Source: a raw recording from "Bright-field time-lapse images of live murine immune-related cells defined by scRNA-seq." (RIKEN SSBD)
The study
The depositors filmed single live mouse cells without labels, then isolated each with an automated cell picker and profiled it by single-cell RNA sequencing, which gave its type. One set covers three cell lines (T cell, leukemia, hematopoietic progenitor); the other covers primary peripheral blood mononuclear cells (CD4+ T, CD8+ T and B cells).

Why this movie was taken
It is one of many recordings in a collection pairing bright-field movies of live cells with sequencing-defined types. It was not chosen for any event and may be uneventful. This cell was typed as a primary blood B cell. No treatment, stimulus or control is recorded; medium, temperature and substrate are unknown. Imaging was greyscale transmitted light on a Nikon Ti2-E, 20x objective, one focal plane; brightness is optical contrast and depends on focus, not a reporter. There are 30 frames, 1 min apart, 0 to 29 min. The single panel is a 32 x 32 µm crop, enlarged 4x to 400 x 400 px (0.08 µm per pixel), with one fixed contrast and no frames dropped or averaged. The crop appears re-centred on the cell in each frame (inferred), so travel across the dish cannot be read. Any other cell in view is of unknown type.

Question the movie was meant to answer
What do the outline, size, internal texture and optical contrast of this cell look like over 29 min, and do any of them change?

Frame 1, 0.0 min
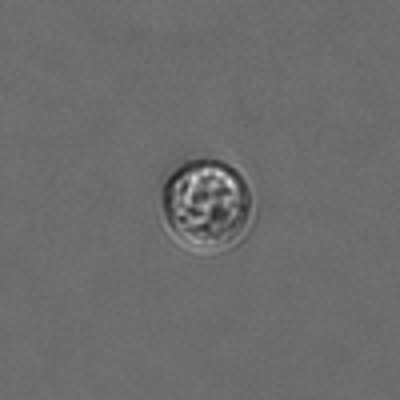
This is a single mouse blood B cell, identified by its transcriptome after filming. A circulating B cell is normally quiescent: a large nucleus packed with condensed chromatin fills most of it, leaving a thin shell of cytoplasm with a few mitochondria and little endoplasmic reticulum. Under the membrane, a contractile actin cortex holds the cell round against its internal pressure, while short microvilli, too fine to resolve here, carry many surface receptors. In other work, antigen binding to the B-cell receptor or chemokine signals on an adhesive surface loosen that cortex, and the cell spreads or polarises with a leading edge and a trailing uropod. With no stimulus recorded, the movie asks whether this cell keeps its shape, size and texture over 29 min.

At the start the cell is rounded and unpolarised. Its outline is smooth and nearly circular, about 7 µm across, as expected for a small resting lymphocyte, with no lamellipodium, uropod or blebs and no neighbour touching it. The unbroken edge suggests an intact membrane under even cortical tension. The coarse mottling inside probably combines clumped chromatin with organelles in the thin cytoplasm, but without a label I cannot separate them, and focus also shapes that pattern. One frame cannot establish viability.

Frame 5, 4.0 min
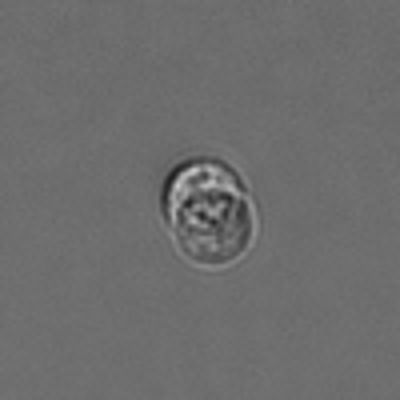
A second round body joins the cell within the first minute, and it is more likely another small cell than an outgrowth. Its rim is about 6.7 µm across, as wide as the first cell, and its centre lies almost 4 µm away. The first cell does not shrink, so a bleb of this size would have nearly doubled the total volume in a minute. A giant balloon, such as is described in necroptotic cells whose membrane fails to rupture (PMC12779560), is therefore less likely, though an early frame alone cannot exclude it. The newcomer may have drifted into contact or been hidden over or under the cell at the start.

It is at first almost featureless, then gains a clearer rim and texture by 4 min. A transparent cell has least contrast near the focal plane, so its early pallor need not mean dilute contents. The two centres close to about 1.5 µm at 3 min and lie about 2.3 µm apart at 4 min, so one body must lie partly above the other. Both are meanwhile carried about 20 µm across the still background between 1 and 4 min and stay within 4 µm of each other. They are therefore either stuck together or borne by the same flow. Neither ruptures, and death is unproven.

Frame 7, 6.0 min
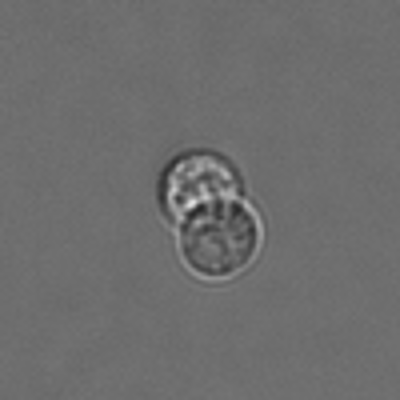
The two bodies are swinging relative to each other rather than inflating. Their overlap decreases as their centres move from roughly 2 µm to 4 µm apart, and the line joining them swings one way by 5 min and partly back by 6 min. Each body stays round and about 6.5-7 µm wide, so there is little sign of fresh fluid entering or of retraction. A loosely anchored pair, tilted by thermal motion or flow, would probably move like this without any work by actomyosin. The pair as a whole keeps moving at about 7 µm per minute, with the dark-rimmed body trailing.

The bodies have opposite contrast, one dark-rimmed with a bright granular interior, the other bright-rimmed with a darker interior, which probably reflects different focal heights as well as composition. The newcomer's rim has strengthened since 1 min while the dark rim has weakened, as would happen if both shifted the same way through focus. Two similar-sized, separately outlined, textured bodies fit a second small cell resting against the first. A stalled balloon with drifting organelles remains possible, but neither body visibly ruptures, so lytic death gains no support.

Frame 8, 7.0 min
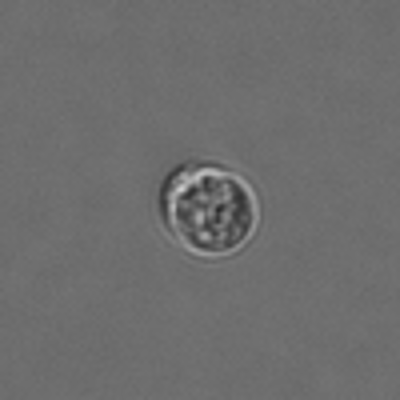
The two bodies have swung back into near-complete overlap, most likely because one has tilted above the other rather than been absorbed. Their centres, about 4 µm apart a minute ago, are now separated by only about 1 µm, and the dark-rimmed body shows as a thin crescent behind the bright-rimmed one. The front body remains about 7 µm wide. If two such spheres had fused, or a full-sized bleb had emptied back into its parent, conserved volume would give a diameter nearer 8.8 µm unless much fluid was lost.

This reversibility further favours two small cells held by a flexible contact, probably adhesion molecules or weak membrane stickiness, rocked by flow or thermal motion. A retracting bleb cannot be excluded, since the hidden body's full outline is not visible. The coarser mottling is probably two textures superimposed in projection, so it is no evidence of chromatin condensation. The surviving smooth rim shows no rupture.

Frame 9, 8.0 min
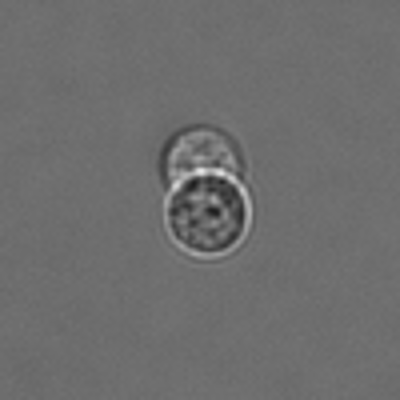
The two bodies have tilted apart again, and the one hidden a minute ago is back at full size. Their centres are now almost 4 µm apart, up from about 1 µm, and each is still about 7 µm wide. An emptied bleb would have had to reinflate and regain its granular texture within a minute without shrinking its parent, so retraction now looks unlikely. Two whole small cells in loose contact is the better reading, though no label shows a nucleus in each.

If they are touching spheres, centres this close in projection mean that one sits largely above the other. A tilt change of only about 25° would then account for the swing, and flow or thermal rocking could probably supply it. That height difference also explains their persistent opposite contrast. The front cell's mottling is finer where the overlap has cleared, supporting superimposition earlier. Neither cell visibly spreads, polarises or ruptures.

The view has also changed subject. It was centred on the dark-rimmed cell until about 3 min, on the pair from 4 to 7 min, and is now centred on the bright-rimmed newcomer. From here on the front cell is most likely not the one present at the start, and which of the two was sequenced is unclear.

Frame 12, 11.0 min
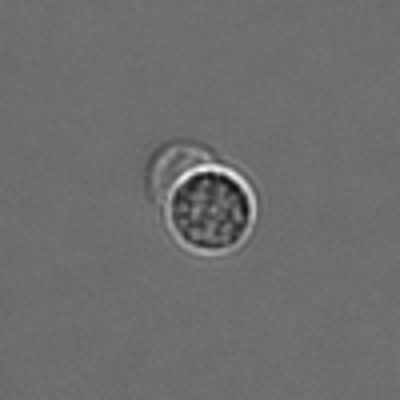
The pair is still pivoting around its contact, which probably gives without breaking. The second body closes to about 2.5 µm centre to centre at 9 min, reopens to 3-3.5 µm, and its bearing around the front cell turns by roughly 45° between 9 and 11 min. Thermal motion alone should turn a free 7 µm sphere by tens of degrees a minute, so passive rocking is enough to explain this, and neither body forms a uropod or spreads.

The second body's dark rim is less than half as strong as at 1 min, and its granular interior is fainter. Over the same time the front cell's bright rim has grown more than fourfold. This opposite change is what two stacked cells would show if both shifted the same way through focus, the upper or lower one approaching the focal plane as the other left it. The front cell itself looked as blank when it first appeared and proved to be fully textured, so fading is weak evidence for leakage. The second body's rim remains about 6 µm across, close to its earlier width.

The front cell stays round at about 7 µm, but its mottling rearranges every minute. Condensed chromatin should not reorganise so fast, so the cell is probably rolling or shifting through focus.

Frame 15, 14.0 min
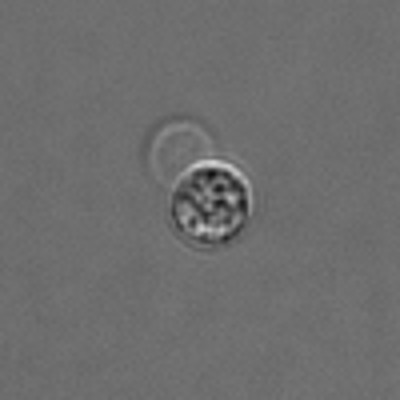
The attached body is still rocking around its contact with the front cell. It swings almost behind that cell by 13 min, with centres about 2 µm apart, then swings back within a minute to about 4.6 µm, the widest separation since it appeared. The link survives this, and neither body shows a leading edge or uropod, so passive rocking remains the simplest cause. The two have now been carried almost 90 µm together, with the second body on the trailing side throughout.

Clear of most of the overlap, the second body is a faint ring with an almost featureless interior. Its dark outer rim is about 6.2 µm across, the same as in earlier frames, so it has not measurably shrunk. The front cell was just as blank at 1-2 min and later filled with texture, so the simplest reading is a whole cell passing close to the focal plane, where a transparent object has little contrast. A ghost that has lost its contents cannot be excluded without a membrane-integrity dye.

The front cell stays round with a steady interior width, but loses part of its bright rim while its mottling coarsens. If the pair has swung nearer to horizontal, as the wide separation suggests, both cells would lie closer to focus and both rims would weaken together. There is no clear shrinkage or rupture.

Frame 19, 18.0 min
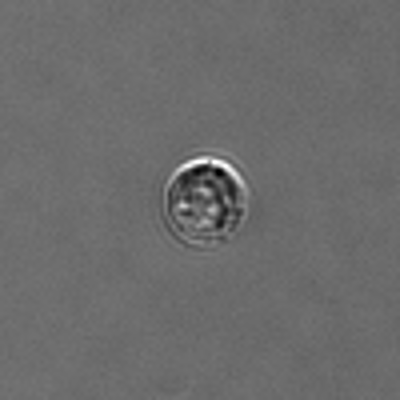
The front cell now appears alone: within a minute its pale partner disappears, and no trace of it returns outside the cell's outline through 18 min. The weak contact has probably broken. The cell itself moves about 10 µm in that minute, but a partner simply left behind would still lie within the field, and none is visible there. The partner may therefore have been carried off faster, moved to a height where it has no contrast, or burst unseen. It could also lie directly over or under the cell, but a body over 6 µm wide would have to stay almost perfectly aligned after minutes of rocking. The cell remains about 6.5-7 µm wide, so it has not taken back a full-sized bleb with its volume conserved.

Its mottling still rearranges each minute, so the partner's visible overlap was not needed; rolling, focus shifts and organelle movement remain likely causes. By 17-18 min a dark arc borders a brighter granular area, perhaps a nuclear edge or a hidden body, and the bright rim has a small notch. A surface fold or the former contact could cause that notch, but without visible collapse it does not establish a membrane tear.

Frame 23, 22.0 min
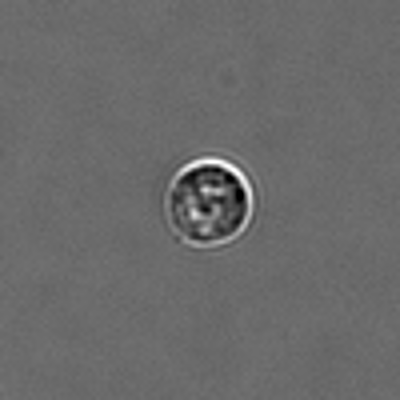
The cell remains alone and rounded, probably as an unattached lymphocyte being carried and turned rather than crawling. It stays about 7 µm wide, with no leading edge, uropod or new bleb, so its cortex still seems to hold it against internal pressure, with no net swelling or shrinkage.

The cell is being displaced at about 7-13 µm per minute. Faint marks that pass it keep step with the whole still background, so they are fixed features and not particles streaming past in the fluid. The motion is in the same general direction as when the cell was paired. Crawling lymphocytes can reach such speeds in other work, but they usually polarise, so passive drift in the medium fits better here; movement of the stage is possible if the marks lie on the optics. Rolling during drift would also explain why the mottling rearranges each minute.

The earlier rim notch is gone by 19 min, so it was not a lasting tear. The bright rim becomes complete and about twice as strong between 21 and 22 min at unchanged width, which probably reflects a small change in height.

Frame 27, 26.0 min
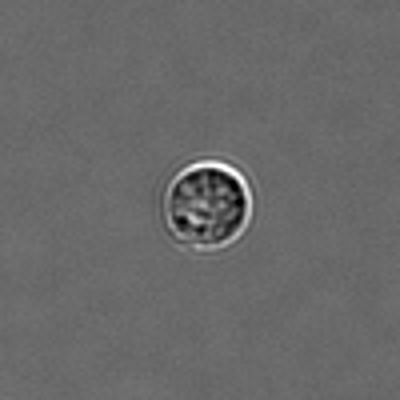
The cell remains a rounded, non-polarised lymphocyte, with its cortex apparently holding a constant size of about 7 µm through 26 min. The one new feature is a small projection, about 1-1.5 µm, that stands outside the rim at 23 min, next to where a dark speck sat at 22 min, and is gone by 24 min. Speck and projection keep their place on the cell while it moves about 8 µm across the background, so this is probably something on the cell surface, such as a brief small bleb, a membrane fold, a tether left by the lost partner or a stuck particle; it is not a fixed mark being passed. The rim then shows a tiny nick at 24 min and a broader interruption by 26 min, so a surface irregularity may be turning in and out of view, without collapse or swelling.

The granules rearrange in most minutes, but from 24 to 25 min much of the pattern survives, turned by about 30° in the viewing plane. A dark central spot recurs from 22 to 25 min. The cell therefore probably spins partly about the viewing axis as well as rolling; lensing through a sphere could also produce the spot. The rim stays brightest on the same side throughout, probably from optics rather than cell polarity.

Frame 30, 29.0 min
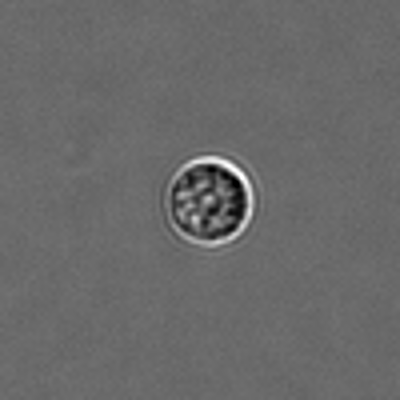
The cell ends the recording round, unpolarised and about 7 µm wide, so its cortex seems to have kept shape and volume since it was left alone at 15 min. It has the same shape and size as the cell at the start but the opposite contrast, and it is probably the newcomer rather than that cell. The gap in its rim at 26 min fades to a weak stretch by 27 min and is closed by 28 min, which argues against a lasting membrane tear and fits a small surface irregularity or a tilt.

At 28 min a dark arc again separates a bright granular region from a smoother crescent, as at 17-18 min, and by 29 min mottling fills the cell. A lasting off-centre structure, perhaps the nuclear edge, probably turned into view and out again, which fits rolling; focus could contribute.

The cell still moves at 9-13 µm per minute. Over the whole recording the tracked view has travelled nearly 240 µm along an almost straight path. Other round lymphocytes in the collection travel at similar speeds, while two with protrusions stay in place, so this looks like passive drift of an unattached cell rather than crawling.

The cell shows no spreading or uropod, as expected of a resting B cell, but its viability and the lost partner's identity remain unproven.

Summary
A resting blood B cell is mostly nucleus, kept round by a contractile actin cortex balanced against internal pressure. The round, unpolarised shape seen here fits that state but does not identify it.

One dark-rimmed body, about 7 µm wide, is present at 0 min. A second, equally wide, bright-rimmed body appears within a minute, most likely another small cell. The two stay together until 14 min while being carried almost 90 µm. Their centres close to about 1 µm at 7 min and reopen to about 4.6 µm at 14 min, probably as flow or thermal motion rocks a loose contact. The dark-rimmed body fades, probably as it nears focus, and is gone after 14 min. The bright-rimmed cell remains, round and about 7 µm wide, while its texture rearranges in most minutes, probably through rolling and focus changes. The tracked view moves 3-13 µm every minute along an almost straight path of nearly 240 µm, which fits passive drift rather than crawling. Neither body visibly spreads, polarises or ruptures.

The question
The movie answers this partly. The centred cell stays nearly circular and 6.5-7 µm wide, as at 0, 11, 22 and 29 min, apart from overlap with the second body and brief rim irregularities at 17-18, 23, 24 and 26 min. Its optical contrast appears to reverse, from a dark rim around a bright interior at 0 min to a bright rim around a darker interior from 8 min. This is mainly a change of subject: the view is centred on the dark-rimmed cell until about 3 min, on the pair at 4-7 min, and on the bright-rimmed cell from 8 min. Within the surviving cell the bright rim strengthens to 12 min, weakens at 14-21 min and doubles at 22 min with no change in width, so height or focus is the likely cause. Internal texture varies from minute to minute without a clear trend, as it does in other round cells of this collection. One focal plane cannot separate organelle movement from rolling or defocus. Viability and activation remain unresolved.

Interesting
1. The final cell is most likely the one that arrived at 1 min. Confidence is high that the view passed from one body to the other, and moderate on identity, since a swap during the overlaps at 3, 7 or 13 min is not wholly excluded. Uncropped footage and picking records would show which cell was sequenced.

2. The second body looks blank at 14 min, but its outer rim keeps its earlier width, about 6.2 µm, and the surviving cell looked equally blank at 1-2 min before its texture appeared. As one rim fades the other strengthens, so a shared shift through focus explains both. Confidence in the fading is high, in membrane damage low. Focal stacks with propidium iodide and a DNA dye would separate defocus from a ghost or an anucleate bleb.

3. The two bodies stay within about 5 µm of each other over almost 90 µm of travel, with the lost one always trailing. A weak adhesion or tether dragged by flow could do this, or simply the same current carrying both. Confidence in prolonged association is high, in molecular adhesion low. Membrane labelling could reveal a tether; integrin blockade, calcium chelation and controlled flow could test adhesion and passive rocking.

4. Drift may report lack of attachment. Round lymphocytes in three sister recordings travel about 235-260 µm in 29 min, while two cells with protrusions stay in place. Confidence in the displacement is high; whether fluid or the stage causes it needs beads fixed to the dish and beads in suspension.

